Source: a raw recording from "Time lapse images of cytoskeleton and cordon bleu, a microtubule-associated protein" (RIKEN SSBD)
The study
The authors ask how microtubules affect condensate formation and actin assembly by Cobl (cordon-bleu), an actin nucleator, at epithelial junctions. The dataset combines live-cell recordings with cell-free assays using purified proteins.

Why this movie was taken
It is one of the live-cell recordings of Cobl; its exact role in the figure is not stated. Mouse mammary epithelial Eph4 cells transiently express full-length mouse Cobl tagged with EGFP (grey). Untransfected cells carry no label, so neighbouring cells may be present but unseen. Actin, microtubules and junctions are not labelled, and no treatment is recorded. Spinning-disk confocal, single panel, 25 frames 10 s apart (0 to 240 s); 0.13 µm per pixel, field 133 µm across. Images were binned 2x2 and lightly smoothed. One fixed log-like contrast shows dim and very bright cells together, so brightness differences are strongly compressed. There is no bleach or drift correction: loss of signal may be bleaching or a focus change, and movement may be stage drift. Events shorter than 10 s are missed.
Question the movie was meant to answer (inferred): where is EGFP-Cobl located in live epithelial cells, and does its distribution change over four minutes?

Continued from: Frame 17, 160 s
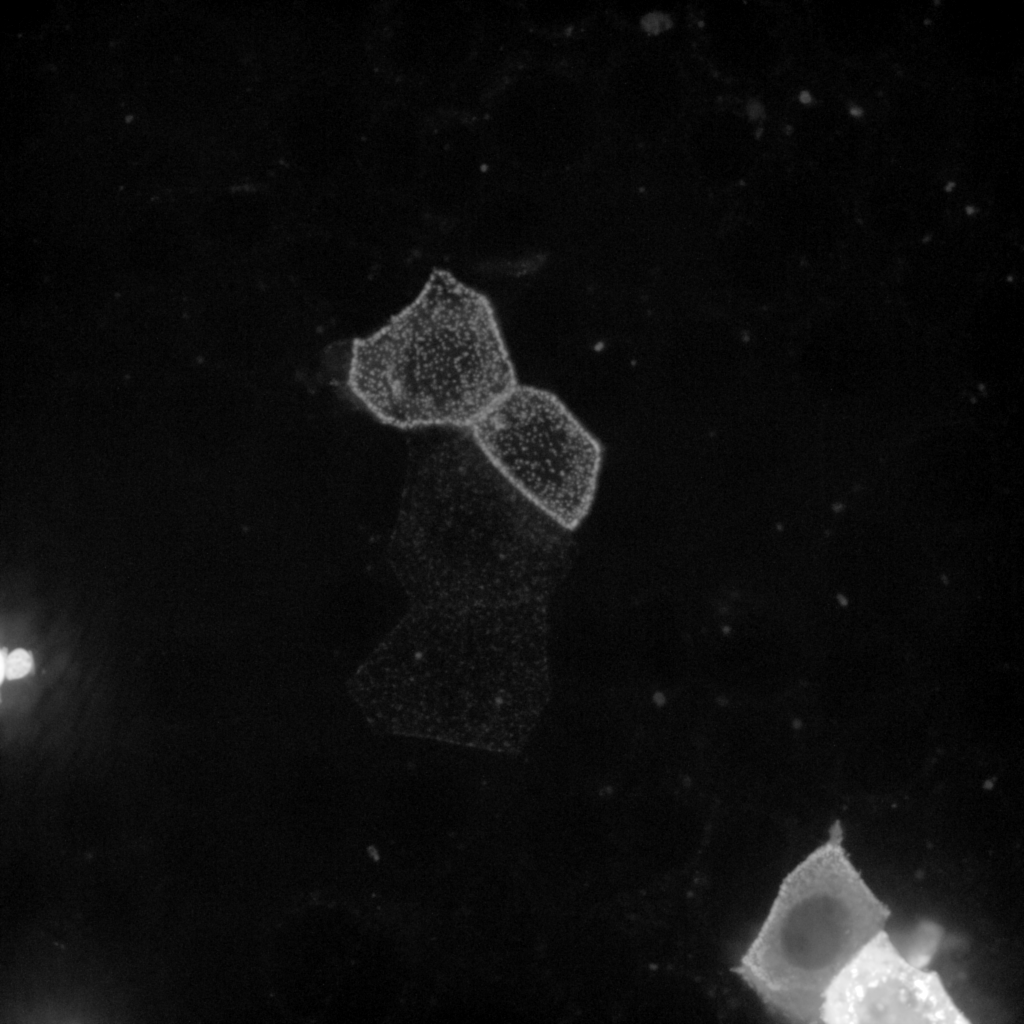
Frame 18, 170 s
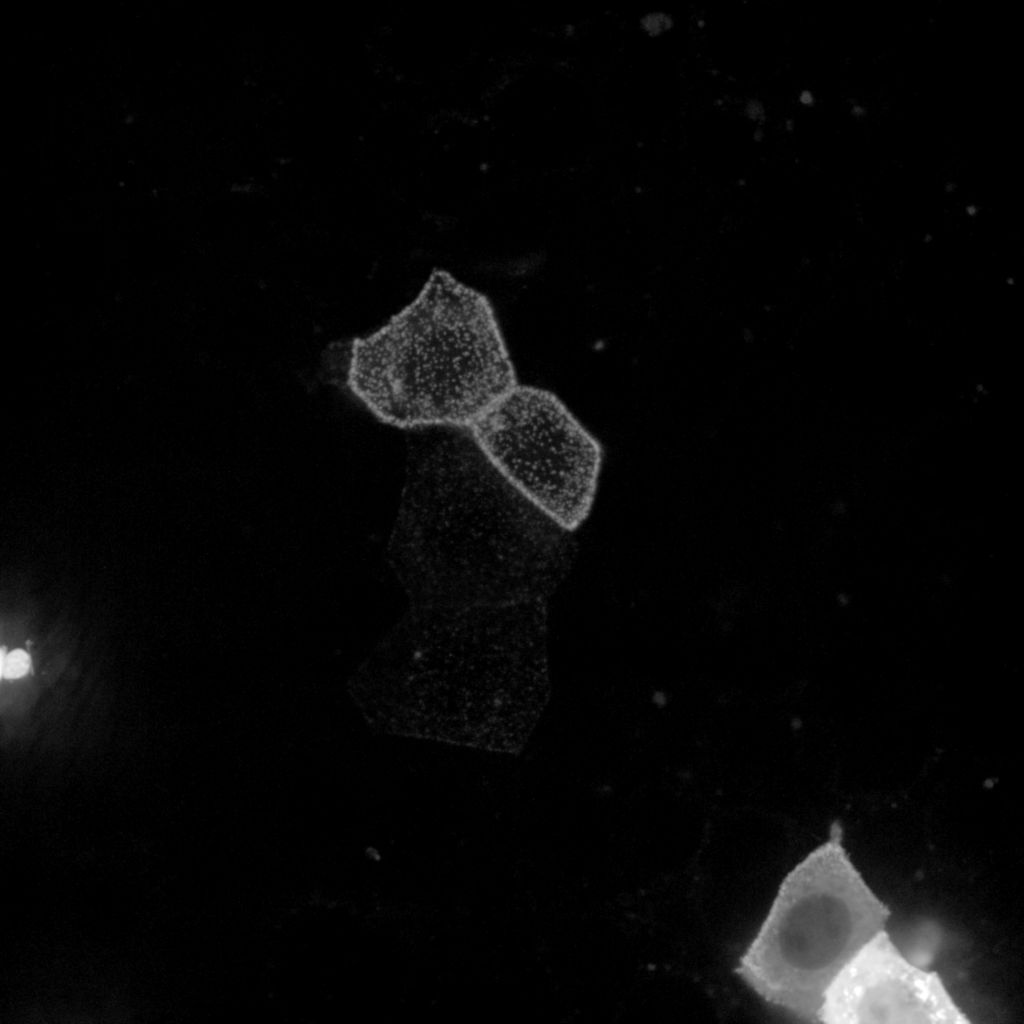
Cobl does not visibly redistribute in these 10 s, even though the whole field dims at once. The two strongly patterned cells keep continuous border lines, and their puncta stand out at least as sharply as before. In the dim cells, the finer puncta fade more than the borders, most of all on one side of the lowest cell, but its largest punctum stays in place, now for 170 s.

The fading is unlikely to be Cobl leaving the cortex, because the haze drops to black everywhere, including over unlabelled cells, which no cell process could do together. A change in illumination or recording level must contribute. The focal plane shifts too: the brightest cell shows fewer aggregates over a clearer, rounded, nucleus-like area, its cytoplasmic neighbour's nuclear shadow is a little more distinct, and the rings in the surrounding sheet fade. The long bright streak near the upper cell's free side now appears as a compact cluster, which may be real gathering or the new plane.

The lobe beside the upper patterned cell keeps its outline and stands out from the darkened background as strongly as before. The bright body near the field's edge now bears a thin projection with a small spot at its tip, consistent with continued blebbing or rotation.

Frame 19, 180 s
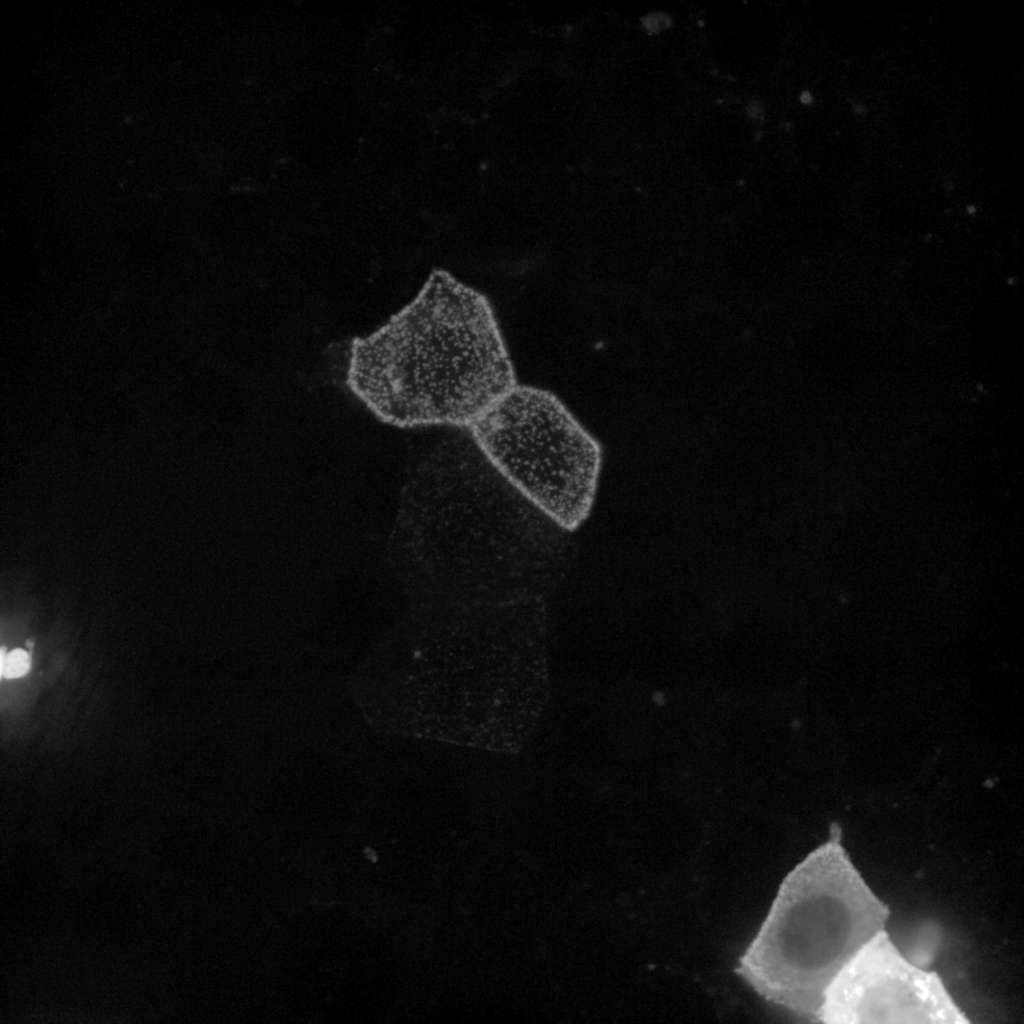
Cobl shows no clear redistribution in these 10 s. The two strongly patterned cells keep continuous border lines and dense face puncta, including the compact cluster near the upper cell's free side, and the lower cell's displaced border stays where it had stopped. The lowest dim cell's largest punctum is still in place at 180 s. Haze returns across the whole sheet, so the blackout lasted a single frame and came from the recording. The dim cells' finer puncta do not recover with it: they are nearly lost on one side of the lowest cell, while the brightest cell still shows fewer aggregates. The focal plane has therefore probably not returned to its earlier level, and the weaker puncta are poor evidence for Cobl leaving the cortex.

The lobe beside the upper patterned cell is fainter but keeps its outline and its rim of tiny spots. It dims along with the finer puncta of the dim cells, so a lasting focus shift explains it better than a protrusion emptying. The adjoining border remains unbroken.

The bright body at the field's edge keeps its thin projection and tip spot, so its blebbing or rotation has slowed for now.

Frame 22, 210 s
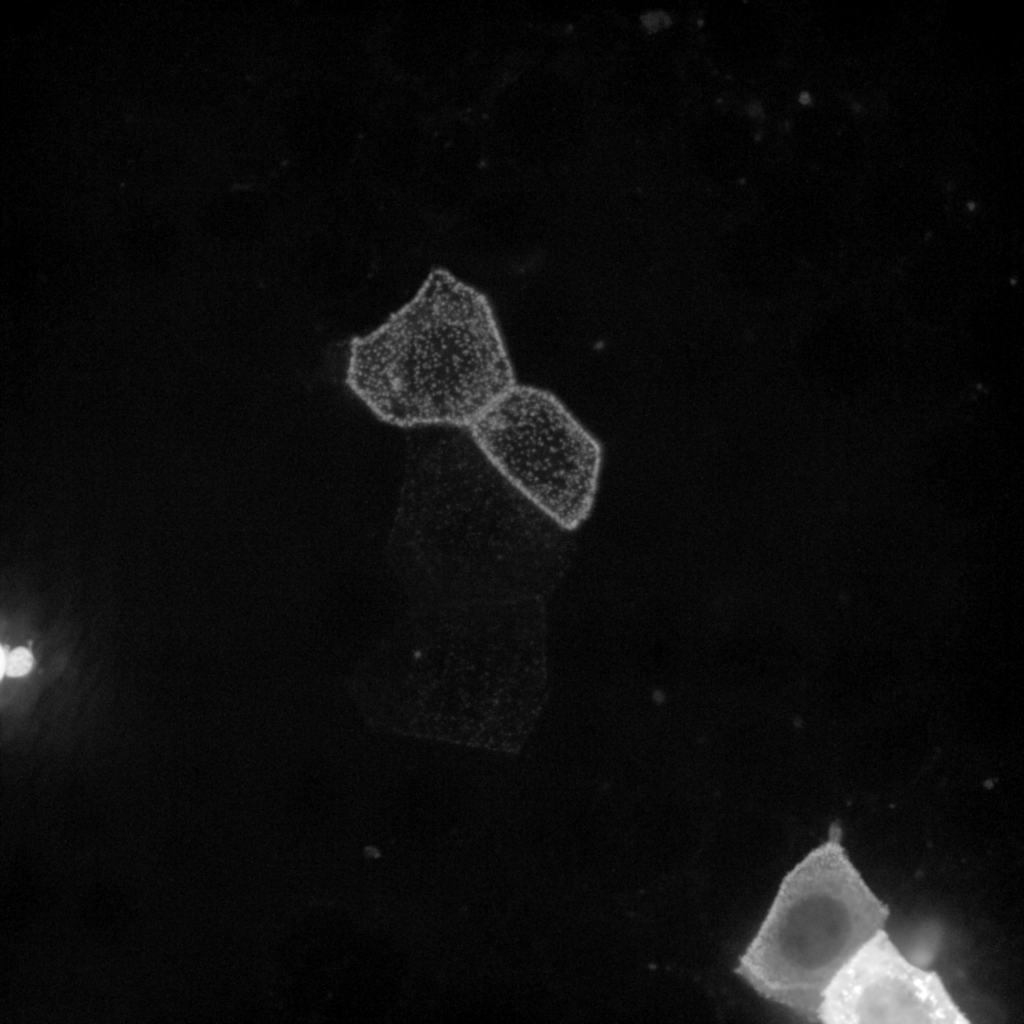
Cobl stays at the cortex through 210 s. The two strongly patterned cells keep unbroken border lines and dense face puncta, and the compact cluster near the upper cell's free side holds its place and shape beside a small area poor in puncta. The lowest dim cell's largest punctum has now stayed within about 0.3 µm for 210 s, far less than free diffusion would allow, so it is probably tethered. The second large punctum in the same cell has crept by about 0.7 µm since the start and grows dimmer, so not every large site is fixed. The dim cells' finer puncta and edges fade a little further while the strong cells change little. The focus shift that began at 170 s, with bleaching, explains this better than Cobl leaving the cortex.

The faint lobe beside the upper patterned cell fades gradually, and its edge and spots are still just visible at 210 s. Because the dim cells fade alongside it, nothing here requires the lobe to collapse.

At the field's edge, the loose bright body shows more of its second lobe and its projection slims, consistent with slow rotation or blebbing.

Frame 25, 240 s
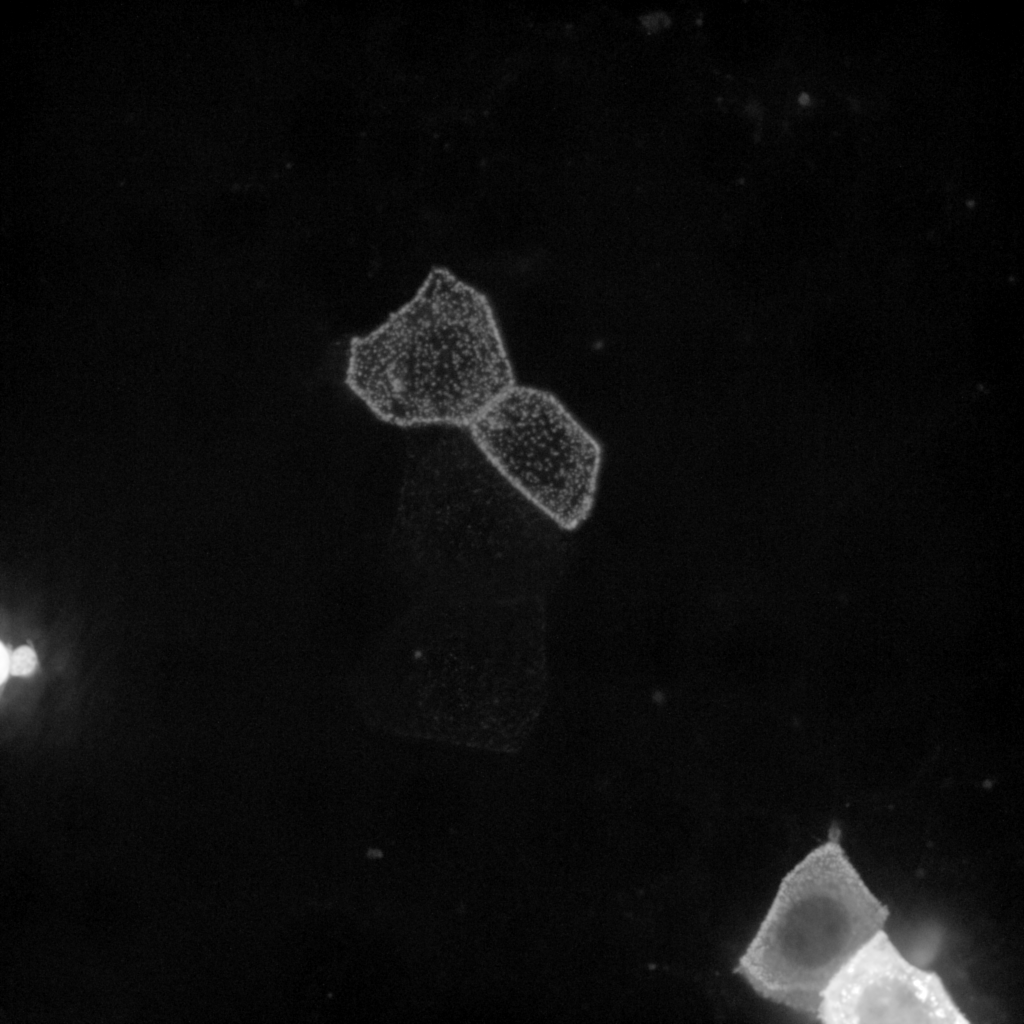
Cobl ends the four minutes in the kinds of place where it began, along the borders and in apical-face puncta of the two strongly patterned cells. Their lines show no gaps, even though the lower cell's border facing unlabelled cells stands about 1.2 µm outside its starting position. The face puncta are as dense as before, but little of their original arrangement remains, so Cobl is probably tied to a cortex that slowly rearranges, perhaps to moving microvilli. The lowest dim cell's largest punctum, by contrast, has stayed put for 240 s. Position alone cannot show how fast molecules exchange, whether the puncta are condensates, or whether they nucleate actin.

In the dim cells, the shared border and finer puncta weaken by 240 s. Scattered specks also fade, and the cytoplasmic cell looks slightly grainier, so a focus shift, perhaps with bleaching, is likelier than Cobl loss. The lobe beside the upper cell is fainter in step with them.

The loose cell's projection appears at the side by 230 s and at the top again by 240 s, so thin processes there move or turn over within 10 s, faster than the slow rotation suggested earlier.

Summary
Cobl seeds actin filaments by binding monomers, and in gut epithelium it is densest at microvillus bases in the apical cortex (PMC7341751). Here, EGFP-Cobl is already concentrated at 0 s along the borders of two adjoining Eph4 cells and in many puncta across their probably apical faces. Two dimmer neighbours show a fainter version. This type of distribution lasts through 240 s, but it is not frozen. The face puncta shift by about 0.1 µm per 10 s and lose roughly half of their starting arrangement within two minutes while their density holds. The lower strong cell's border facing unlabelled cells bows outward by about 1.2 µm between 0 and 120 s, then stops, and its Cobl line never breaks. The lowest dim cell's largest punctum stays within about 0.3 µm throughout. Cobl is therefore probably held in a cortex that itself moves.

The dim cells' finer puncta dip at 60 to 80 s and recover by 110 s, then drop lastingly from 170 s, when the whole field also darkens for one frame. Focus changes and bleaching explain this better than Cobl loss. A faint lobe beside the upper cell is present from the start and fades with the dim cells. The largest movements belong to loose, probably dying material that drifts along the field's edge; one group of round bodies leaves by 160 s.

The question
The movie answers the question partly. Cobl sits at cell borders and in face puncta in the patterned cells, as the 0, 70, 140 and 240 s frames all show. I saw no transfer between these places over four minutes, although individual puncta rearranged and one border moved. A brighter cell instead holds much of its Cobl in the cytoplasm, and its brightest neighbour contains aggregates, so location differs between cells. The result is clear for the two strong cells; the focus change after 160 s leaves the dim cells less certain. Without other markers, treatment or photobleaching, the movie cannot show whether puncta are condensates, whether microtubules affect them, or whether they build actin. In the dataset's bleaching recording of a HEK293 cell, a membrane condensate regained about half of its lost signal within some two minutes in place, so exchange could also be fast here.

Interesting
1. Strongly and weakly expressing cells share the border-and-puncta pattern, whereas the brightest cells hold Cobl mainly in cytoplasm or aggregates, one of them still with a brighter rim. Cortical binding sites may saturate, but focal depth could contribute. Confidence is moderate. Z-stacks across cells with measured expression, compared with endogenously tagged Cobl, would test this.

2. The strong cells keep Cobl lines on borders facing dim or unlabelled cells as well as on their shared border, and one such border keeps its line while moving 1.2 µm. A neighbour probably does not need high EGFP-Cobl, although its endogenous Cobl is unseen, and Cobl seems to travel with the junction. Confidence is moderate. Mixing tagged cells with Cobl-knockout cells, with junction and myosin markers, would test it.

3. Most face puncta rearrange over minutes, while the lowest dim cell's largest punctum stays fixed. Small puncta could ride on microvilli, which move and turn over in 7 to 15 minutes in another epithelial line (PMC10830128), and the fixed one could be a different structure. Confidence is moderate for the rearrangement and low for its cause. Fast z-stacks with ezrin, actin and vesicle markers, plus photobleaching recovery, would separate these possibilities.

